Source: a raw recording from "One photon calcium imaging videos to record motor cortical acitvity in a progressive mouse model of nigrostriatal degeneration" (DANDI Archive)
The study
The authors image primary motor cortex (M1) repeatedly in MitoPark mice, which gradually lose nigrostriatal dopamine neurons, and in control mice, at several ages during a reach-to-grasp task.

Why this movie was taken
It is one of many sessions in that longitudinal collection, not chosen for its content. MitoPark mouse ncb1789, 14-week age point, freely moving; reach times are not given. Viral CaMKII-GCaMP6f labels excitatory neurons, listed as layer 5 intratelencephalic, and brightens as calcium rises when a neuron fires. A head-mounted one-photon microscope views M1 from the side through a prism lens. Left: fluorescence with out-of-focus glow; any blood vessels look dark. Right: local dF/F in the same field, with a 25 px blur subtracted to remove field-wide changes, zeroed at each pixel's 25th percentile, from -0.3% (black) to +4.3% (white); active neurons flash as bright spots, but vessel edges can also show with motion or width changes. Recorded at 20 Hz, 7 raw frames averaged per frame (about 0.35 s), so brief events are blurred; 0 to 59.45 s of a longer session. No motion or bleaching correction was applied here. Scale not recorded; orientation may be rotated or mirrored.

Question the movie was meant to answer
Which M1 neurons are active, when and how strongly, in this mouse at this age, for comparison with other ages and with controls?

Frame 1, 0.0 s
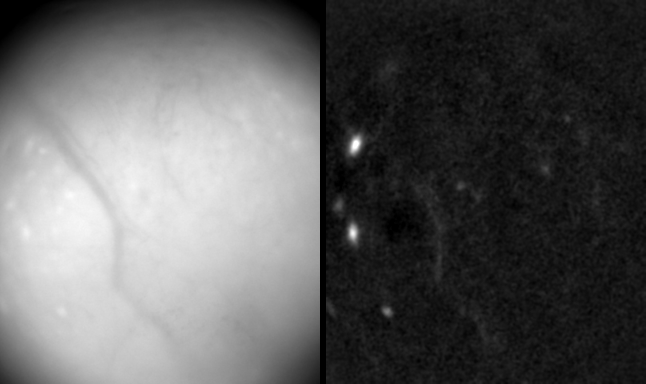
The system is a patch of primary motor cortex in a MitoPark mouse, where excitatory, probably layer 5 intratelencephalic, neurons carry GCaMP6f. These cells link cortical areas across both hemispheres and project to striatum, and their firing normally helps shape reaching and grasping. Spikes open voltage-gated calcium channels, calcium binds GCaMP6f, and fluorescence rises within a fraction of a second, then falls more slowly as calcium is cleared. In MitoPark mice, midbrain dopamine neurons progressively lose mitochondrial function and die, so M1 loses dopamine's influence mainly through basal ganglia–thalamic loops. M1's own sparse dopamine fibres reach its deep layers (PMC3937764) and may thin out too, but nothing here reports that. The recording asks which cells fire, when and how strongly at this stage.

At the start, activity is sparse. Two neurons on one side of the large branching vessel have strongly raised calcium, a third further along that side is moderately active, and a few others are faint, including some across the vessel. Most of the labelled population sits near its own low baseline, though weak or deep activity could be lost in the out-of-focus glow. The two strong cells probably fired bursts just before or during this frame. The faint band along the vessel more likely reflects slight brain movement or a change in vessel width than neuronal firing.

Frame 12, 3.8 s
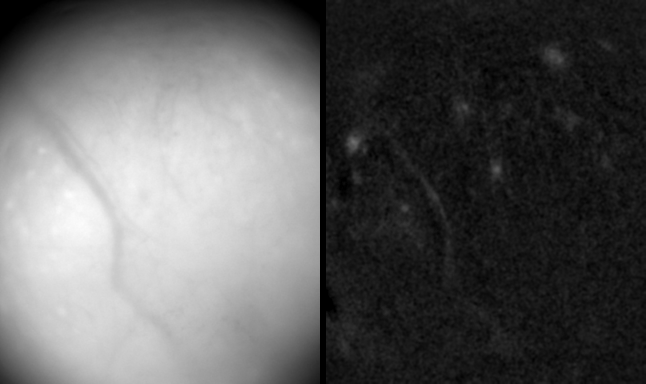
Activity is passing from the first group of neurons to a different, weaker set. The lower of the two neurons that began with high calcium loses about half its signal within 0.7 s, flickers up once at 2.1 s, probably with a few more spikes, and is near baseline by 3.5 s, as expected when firing stops and calcium is pumped out and buffered. The upper signal lasts longer, partly because a second neuron about half a cell width away brightens at 2.8 s while the first is fading, so it is probably not one cell firing throughout. The moderately active third cell fades with a time constant near 4 s, slow for GCaMP6f after a few spikes.

Near the vessel, another neuron brightens at 3.1 s and is nearly gone by 3.8 s, suggesting a short burst. Across the vessel, several dim, broad spots have now appeared, probably neurons partly out of focus. A dark patch on the near side fills in between 2.4 and 3.1 s and becomes faintly bright by 3.8 s. The brain moves by less than half a pixel, so this is probably a broad, deeper neuron leaving a silent period: a cell quieter than usual looks dark against its own baseline. Without reach times, this turnover cannot be tied to movement.

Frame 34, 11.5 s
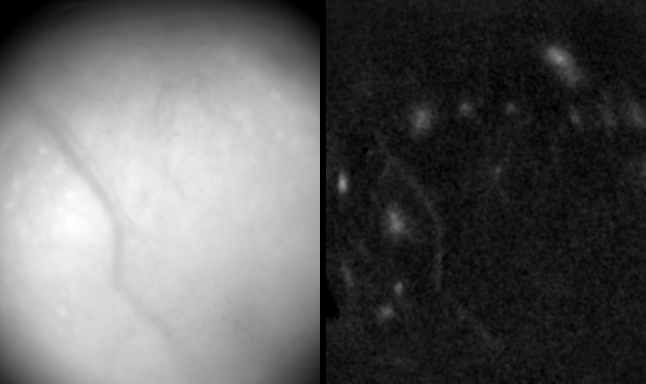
The M1 population goes nearly quiet, then a larger set of neurons becomes active over several seconds. The cells active at 3.8 s have mostly returned to baseline by 5.2 to 6.3 s. One neuron far across the vessel stays raised in every frame, too long for one GCaMP6f transient, so it probably keeps firing or bursts repeatedly. By 11.5 s its signal has widened to one side, probably because a neighbour has joined it.

At 7.7 s two dim cells seen across the vessel at 3.8 s brighten again in the same places, supporting the earlier reading that they are neurons rather than focus changes. Others join by 9.1 s. On the near side, one cell is raised at 9.1 s, and a compact cell near the vessel flashes at 10.1 s and fades. Just beside it, a broader, probably deeper source grows steadily through 11.5 s; it lies where the dark patch was at the start. A neuron at the near edge switches on at about 10.5 s, and two more appear by 11.5 s. This staggered recruitment suggests changing network drive, perhaps around a movement. Stretched signals at the field edge may partly be brain motion.

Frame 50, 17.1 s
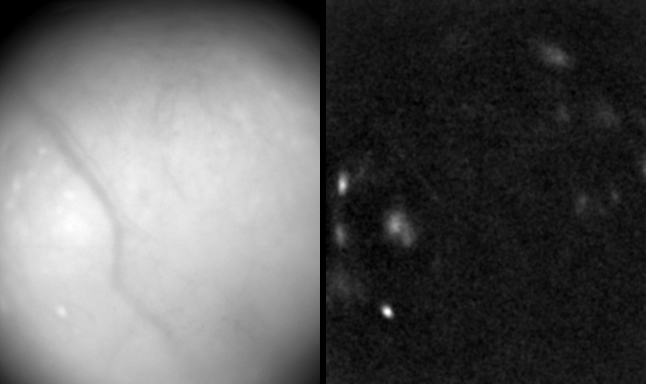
M1 activity shifts toward a few strongly active neurons on the near side of the vessel, while much of the group across it quiets. The lower neuron, only faint at 11.5 s, climbs steeply to a peak at 14.0 s, and a thin process rising from it lights up while the soma is still climbing. This is probably a dendrite, perhaps the apical one, filled with calcium as spikes travel back into it. The process has faded by about 15 s, but the soma falls along a smooth exponential with a time constant of about 4 s, the same as its decline in the first seconds. Most of its spiking therefore probably fell within the 2.5 s rise, and the long tail is mainly slow calcium clearance. Layer 5 neurons of visual cortex also show slower calcium signals in the soma than in the dendrites (PMC6974354).

Two neighbours sustain or repeat activity: the broad source near the vessel stays raised, and the edge cell rises and falls, peaking at 14.3 s. Another cell beside it joins by 13.3 s. By 17.1 s a second cell probably joins the broad source. Across the vessel, the far neuron slowly weakens but remains active, as two dim cells appear.

The vessel band comes and goes between frames, supporting motion rather than firing.

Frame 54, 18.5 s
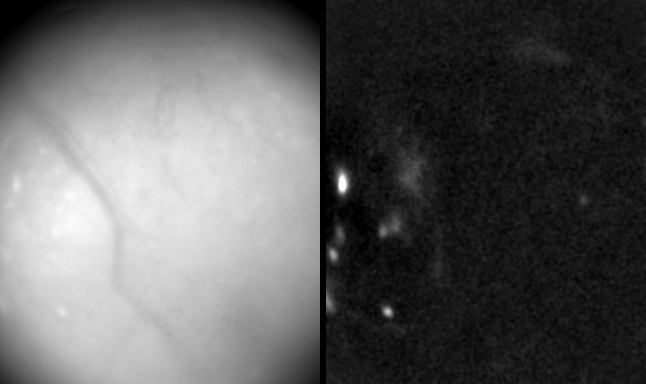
M1 activity concentrates further on the near side of the vessel, where individual neurons take turns rather than firing as one group. Beside the pair near the vessel, a compact neighbour appears at 17.5 s, peaks at 17.8 s and is fading by 18.2 s, as expected for a short burst. The broader pair declines over the same interval. The edge cell does the opposite: its calcium climbs through 18.5 s, so its firing is probably increasing. Further along that edge, another neuron flares within about 0.7 s, peaks at 18.2 s and is already falling at 18.5 s, when one more appears. The lower neuron continues its slow decline.

Across the vessel, the far neuron falls close to baseline and the two dim cells fade, so its long active period is probably ending. Staggered timing suggests changing synaptic drive, but no reach can be assigned.

A broad glow grows over the vessel from 18.2 s while the brain hardly moves, so an out-of-focus neuron is more likely than displacement; a change in vessel width is still possible.

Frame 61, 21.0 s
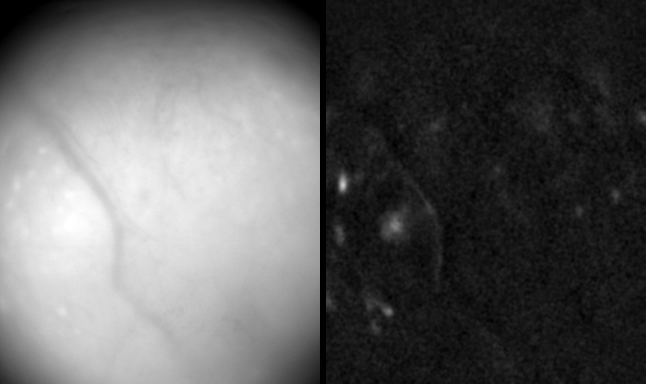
M1 activity near the vessel passes from cell to cell as the edge neuron winds down. At 18.9 s the vessel borders and fine tissue texture flash across the field, so the brain briefly shifted, perhaps because the mouse moved; this sharp signal is not firing. Beside the pair, one compact neuron peaks at 19.2 s, then another closer to the vessel at 19.6 s. Both fade within about a second, consistent with short bursts. The broader source there, which had been fading, strengthens again to a peak near 20.6 s and is still raised at 21.0 s, so it probably fires anew; it is likely a deeper, out-of-focus neuron or overlapping cells and their processes.

The edge cell declines with a time constant near 2.7 s. That is slow for GCaMP6f after a few spikes, so its firing may be tapering, but slow calcium clearance in this cell would look the same. By 21.0 s the lower neuron is dimmer, while neighbours or a process beside it brighten.

Across the vessel, a few dim cells take turns from 19.2 s, suggesting weak, scattered recruitment. The earlier glow over the vessel began before the shift and outlasts it, making an out-of-focus neuron more likely.

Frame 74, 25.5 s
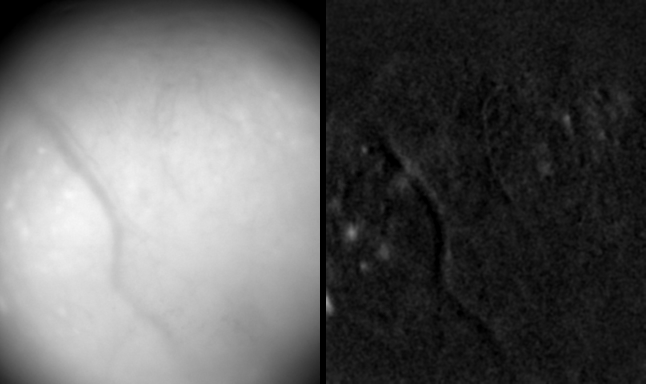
The active set near the vessel winds down, and M1 turns over to different neurons. The broad source there fades gradually from 20.6 s and is weak but still visible at 24.1 s; calcium decay alone would probably have ended it sooner, so firing likely tapered. The edge cell keeps its slow decline. The lower cluster brightens twice, at 21.7 and again near 23.8 s, probably brief bursts in several cells or their processes.

Across the vessel, a few far cells become active from about 23.1 s, peak near 23.8 s and fade, as the near side goes quiet. By 24.8 s, a cell just beside the old edge neuron, in the place of a faint one seen at 0.0 s, and another further down that border have brightened; the latter, already faint at 24.1 s, stays active at 25.5 s. A diffuse glow over the vessel at 24.8 s sits where the glow of 18.5 s was, with hardly any brain shift, so an out-of-focus neuron probably recurs there.

At 25.5 s, paired dark and light borders along both large and fine vessels show that the brain has shifted by about half a pixel. The compact near-side spots appearing then may be newly firing neurons, but displaced somata could contribute.

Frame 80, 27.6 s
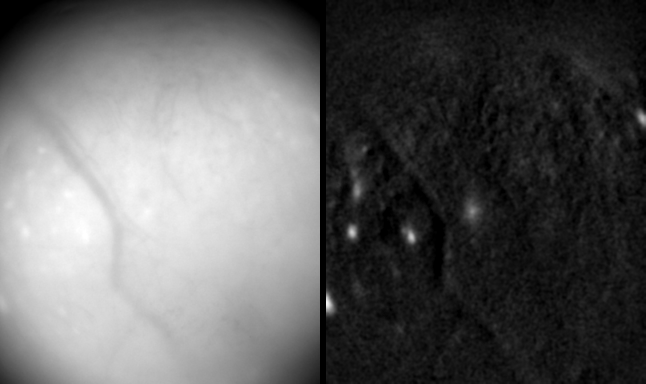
A new M1 ensemble builds up over about two seconds, on both sides of the vessel. One near-side neuron, already raised at 25.5 s, climbs to very high calcium by 26.6 to 26.9 s, then declines. Vessel borders show that the brain stays displaced, but they change far less than this cell, which makes real firing the better reading of that spot.

A second neuron closer to the vessel appears at 26.6 s and keeps brightening through 27.6 s. GCaMP6f rises much faster than this after a single burst, so spikes are probably accumulating. Just across the vessel, a broader source grows in parallel, probably a deeper neuron. The lower edge cell dims and then strengthens again, while another near-side cell and one at the far edge join by 27.3 to 27.6 s.

The far cells seen at 25.5 s fade. Overlapping recruitment suggests shared input, but not necessarily direct connections. A faint, brief strand below may be a neurite or a shifted fine vessel.

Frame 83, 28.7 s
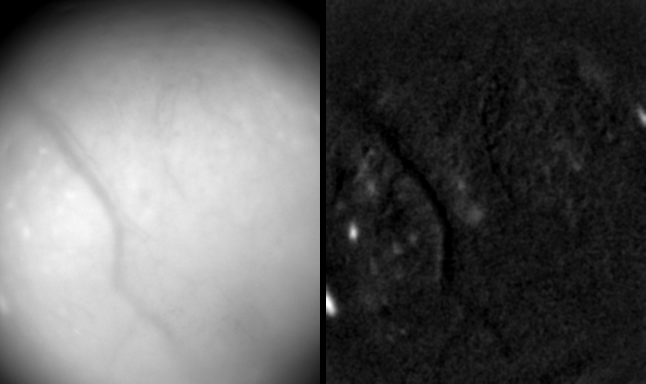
The ensemble that built up by 27.6 s is already breaking apart, with some M1 neurons stopping while others keep firing. The neuron near the vessel, which had been brightening for about a second, turns down after 27.6 s and is faint by 28.7 s. That pace fits GCaMP6f decay after firing largely stops. The broader source just across the vessel fades more gradually, so a little firing may continue there. A compact near-side neuron brightens again at 28.3 s and the lower edge cell climbs through 28.7 s, so both are still spiking. The cell at the far edge peaks at 28.0 s and is already declining.

At 28.3 s the vessel borders almost vanish, so the brain is near its usual position, yet these cells still stand out, which supports real firing. A small cell beside the fading neuron is clearest then and dims by 28.7 s, probably a brief, weak burst. The vessel then reappears with its light border on the opposite side, indicating a reversed shift, so the faint near-side spots at 28.7 s are uncertain.

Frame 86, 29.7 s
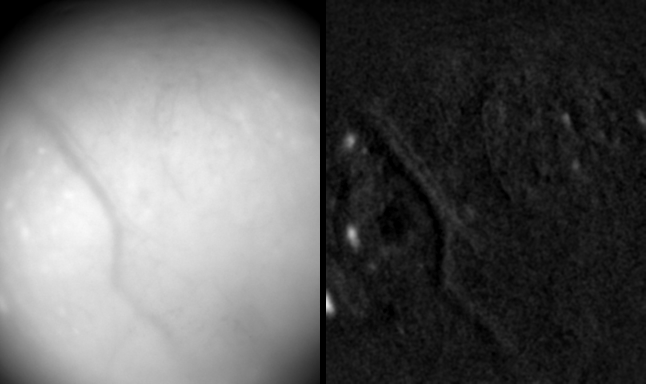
The ensemble keeps dissolving, with two persistent near-side neurons outlasting it while others fire briefly. A cell between them, not evident at 28.7 s, is clearly raised at 29.0 s, dimmer at 29.4 s and nearly gone by 29.7 s. This fits one short burst followed by calcium clearance. A diffuse patch beside the lower edge cell rises and fades with it, perhaps from deeper cells or neurites. The compact neuron and lower edge cell stay raised, so they probably keep spiking, while the far-edge cell and the broad source across the vessel decline.

Most faint near-side spots from 28.7 s weaken as the brain settles, suggesting displacement helped produce them; one remains through 29.4 s and is probably a neuron.

By 29.7 s a neuron near the vessel's upper end and two far cells have brightened. The first and one far cell were already faint at 29.4 s, when vessel borders were weak, supporting real firing. The other appears only with a renewed shift, so it is less certain.

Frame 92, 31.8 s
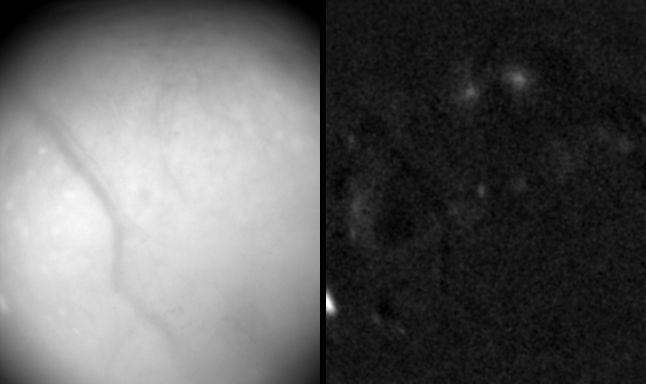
M1 activity crosses the vessel: the near-side ensemble winds down and neurons in a previously quiet region are recruited. The compact near-side neuron dims with a time constant near 2.4 s, about twice as slow as its fall in the first seconds of the recording, so its firing probably tapers off. The cell near the vessel's upper end fades within about a second of its 30.1 s peak, which calcium clearance alone could explain. The lower edge cell remains strongly active. A diffuse glow lingers between the fading cells, perhaps from deeper neurons or neurites.

Across the vessel, a broad source appears at 31.1 s and a second beside it by 31.5 s; both are stronger at 31.8 s. Their build-up suggests accumulating spikes, and their soft outlines suggest slightly out-of-focus neurons. Closer to the vessel, one small cell peaks at 31.1 s and fades, while its compact neighbour stays raised.

Vessel borders have nearly vanished since 30.4 s, so motion is an unlikely cause of this recruitment. Shared synaptic drive could explain the close timing of the broad pair, but no reach can be assigned.

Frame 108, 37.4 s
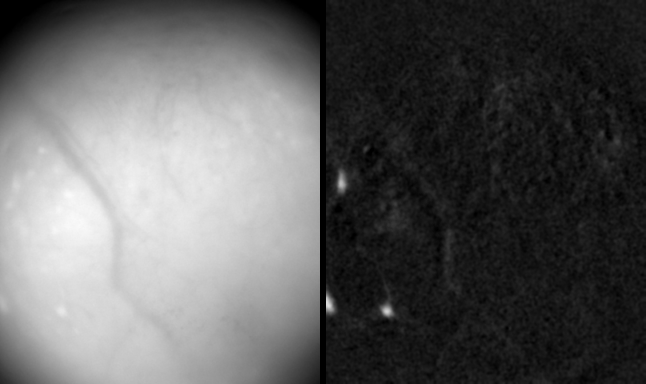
M1 activity across the vessel breaks up, and by 37.4 s strong firing is back in a few near-side neurons. One of the broad pair recruited by 31.8 s stops by about 32.5 s; the other dims, then brightens again at 33.6 to 33.9 s, probably a second burst, as a few dim cells across the vessel also become active. A far cell and a small cell beside the vessel peak at 35.0 s, when the brain is in place, and fade. The lower edge cell stays bright in every frame and rebounds at 35.0 s, so it keeps spiking.

On the near side, one cell that flashed at 29.0 s flashes again at 33.6 s, and a compact neuron near the vessel, in the place of the one seen at 3.1 and 19.6 s, bursts at 36.0 s. Between 36.8 and 37.4 s the lower neuron's calcium climbs steeply, and a thin process rising from it fills with calcium. This looks like the cell and process seen at 12.6 to 14 s, which supports a dendrite invaded by back-propagating spikes. A compact edge neuron brightens too.

The brain is shifted from about 35.3 s and stays so through 37.4 s, but the shift is steady while these somata brighten several-fold, so displacement does not explain them.

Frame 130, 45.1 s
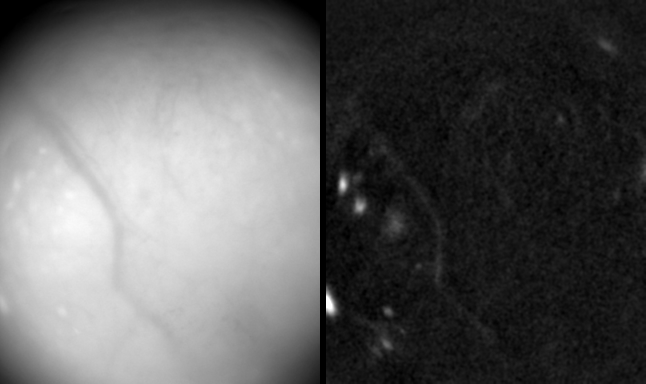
M1 activity on the near side passes from one dominant neuron to a wider group. The lower neuron's calcium peaks near 38.5 s, with its thin process clearly filled; by 39.9 s the process has largely faded while the soma stays very bright. At the same soma brightness, the process shows on the rise, at 37.8 s, but not on the fall, at 40.6 s, so it is not just a dim signal dropping out: the dendrite probably clears calcium faster and tracks the spiking more closely. The soma then decays with a time constant of about 4 s, just as after 14 s. A repeated, fixed rate points to slow clearance in this cell rather than tapering firing.

The upper edge neuron stays raised with repeated rebounds, so it keeps bursting. The lower edge cell sinks to its weakest near 42.3 s, then strengthens sharply by 45.1 s. At 41.6 s three or four near-side cells flash together, the strongest near the vessel. A cluster below the fading neuron appears at 43.7 s, and by 45.1 s a compact cell and a broad, probably deeper source have joined nearer the vessel. Vessel borders change only weakly then, favouring real recruitment, perhaps through shared input.

Across the vessel, the far neuron active from about 4 to 17 s brightens again near 41.6 s, diffuse cells follow at 42.7 s, and another appears at 45.1 s.

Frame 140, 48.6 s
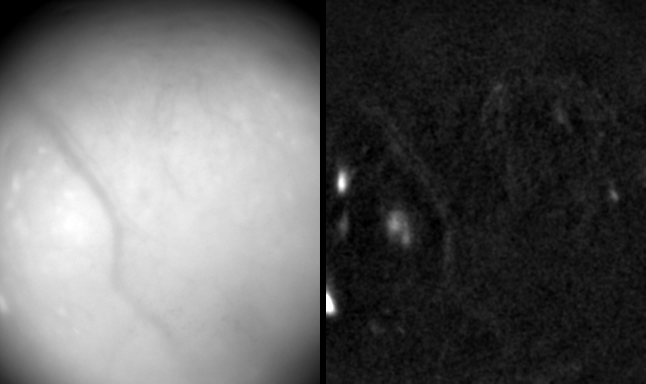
M1 activity narrows to a few near-side neurons, and the strongest, the lower edge cell, lights up what is probably one of its dendrites. A thin process leading away from this soma is faint at 45.1 s, clearest at 46.9 s and nearly gone by 48.6 s. Vessel borders are weak at its peak, favouring calcium entry, perhaps from back-propagating spikes, over displacement. The soma peaks at about 47.2 s and has lost only about a quarter of its signal by 48.6 s, so here too the process is bright while the soma is climbing and clears well before it. Since the process reaches toward the cluster reported at 43.7 to 45.1 s, some of that signal may have been neurite rather than separate cells.

The compact cell below the upper edge neuron declines over about 3 s with small rebounds, so its firing probably tapers. A neighbour at the edge peaks near 46.9 s. The broad source stays raised, then strengthens and gains a side lobe by 48.6 s, probably a second neuron joining, while the upper edge neuron dips and recovers.

Across the vessel, a field-edge source fades after 46.9 s, and a far cell brightens by 48.6 s.

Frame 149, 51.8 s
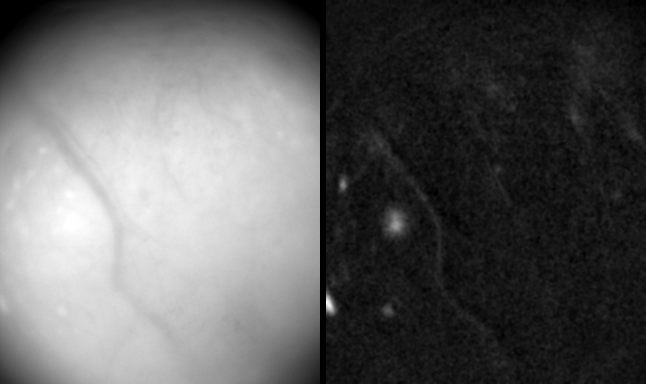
The near-side M1 ensemble thins out as several neurons stop firing at different times, leaving two persistent sources. The upper edge neuron is strongest near 49.0 s and then declines with a time constant near 2.6 s, matching its fall after 19.6 s; that repeat suggests the pace is set mostly by this cell's own calcium clearance. The cell below it also brightens at 49.0 s but is gone by 50.4 s. A faint strand between them at that moment may be a shared neurite.

The broad source loses its side lobe by 50.4 s while its core stays raised. This separate decay supports the earlier reading of a second neuron. The core dips slightly and recovers by 51.8 s, so it probably keeps spiking. The lower edge cell still looks bright, but its calcium falls steadily throughout, so its firing has probably dropped.

Near the lower edge cell, a pair of spots flashes at 49.7 s, probably a short burst, in the place of the cluster active at 21.7 s. By 51.8 s the lower neuron, active strongly at 14 and 38.5 s, is starting to rise again. Across the vessel, the far cell peaks near 49.7 s and fades. The brain shifts briefly at 49.3 s but little by 51.8 s, so the diffuse far streaks then may be real, though out of focus.

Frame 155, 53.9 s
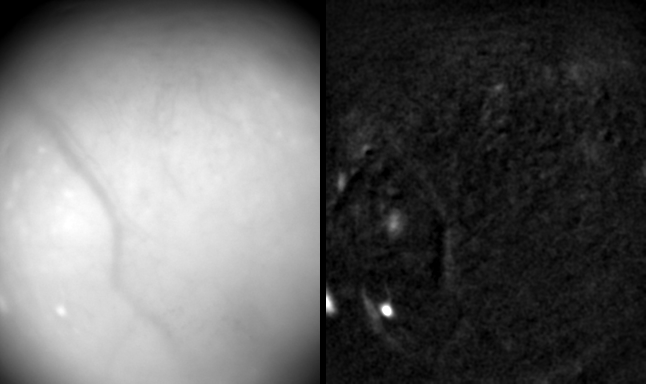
The lower neuron fires strongly again, and calcium spreads into the thin process rising from its soma. The soma, already rising at 51.8 s, climbs for about 2 s to a peak near 53.5 s, close to its heights at 14.0 and 38.5 s. The process becomes clear at 52.8 s, persists through 53.5 s and weakens by 53.9 s while the soma stays very bright. This third occurrence, again bright during the soma's rise, strengthens the reading of a dendrite invaded by back-propagating spikes. The brain is near its usual position at 52.5 s, when the soma is already bright, so displacement did not cause the rise.

The lower edge cell, which had been declining, brightens with it and peaks at 53.2 s, perhaps through shared input. The upper edge neuron rebounds at 53.2 s, then dims. Two cells below it peak in turn at 53.2 and 53.5 s, suggesting brief, staggered bursts. The broad source stays raised, then weakens slightly, and a far diffuse source fades by 53.9 s.

At 53.9 s, paired dark and light borders show a brain shift; a curved band beside the lower neuron could be displaced tissue, a neurite or a neighbouring cell.

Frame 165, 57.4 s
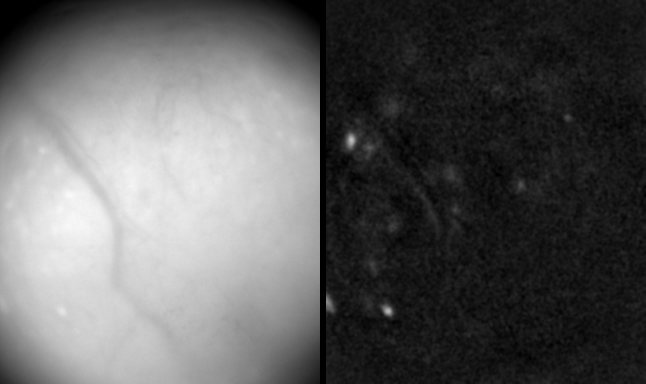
The sustained near-side firing winds down while M1 recruits a neuron near the vessel's upper end and a few cells across the vessel. The lower neuron's thin process fades first and its soma decays with the same time constant, about 4 s, as after its two earlier peaks. Its spiking probably ended soon after 53.5 s, leaving slow clearance. The lower edge cell also weakens by 57.4 s. The broad source dims gradually and is weak by 57.4 s, ending a long active period. The upper edge neuron rebounds at 54.6 s, then fades by about 56.3 s.

The neuron near the vessel's upper end appears at 56.7 s and is strong by 57.4 s, beside a dimmer companion. It sits exactly where a neuron fired at 29.7 to 30.1 s, so it is probably the same cell. Across the vessel, a small cell beside it flashes at 56.0 s, where one flashed at 35.0 s, and a farther cell rises from 55.6 s, peaks around 56.3 to 56.7 s and weakens. Vessel borders show a shift strongest at 56.0 to 56.3 s, but the new upper-end neuron brightens as it subsides, favouring real firing.

The curved band beside the lower neuron persists at 54.6 s, when the brain is back in place, then shrinks to a spot, so part of it is probably a neurite or neighbouring cell.

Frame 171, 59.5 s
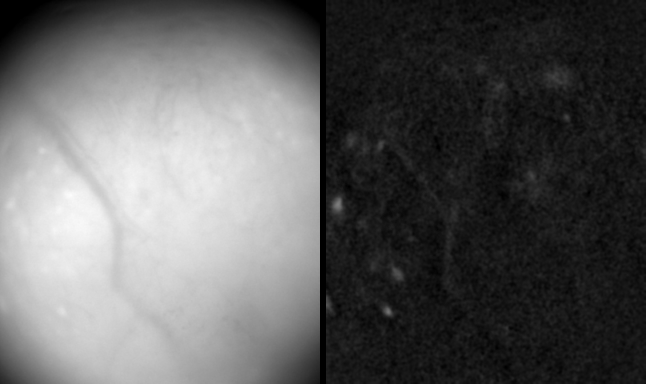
M1 activity turns over once more, with a short burst near the vessel's upper end giving way to an edge neuron and a far pair. The upper-end neuron stays strong at 57.7 s and is faint by 58.4 to 58.8 s, consistent with calcium clearance after firing largely stops. An edge neuron then brightens at 58.8 s and stays raised. It lies beyond the upper edge neuron, which is still near baseline, and matches the cell seen faintly at 0.0 s and active at 24.8 s. Two neighbours below it take turns, one peaking at 58.8 s, where a cell also flashed at 29.0 and 33.6 s, and the other appearing at 59.5 s. The lower neuron keeps its slow decline.

Far across the vessel, two broad, probably out-of-focus neurons build up together from 58.1 to 58.8 s, suggesting shared drive; one then fades sooner. Vessel borders are weak at 58.8 s, favouring real firing. A strong brain shift follows at 59.1 s, so the diffuse far patch at 59.5 s is uncertain.

Across the minute, M1 uses small, changing sets with recurring members. Linking this to dopamine loss requires controls and reach times.

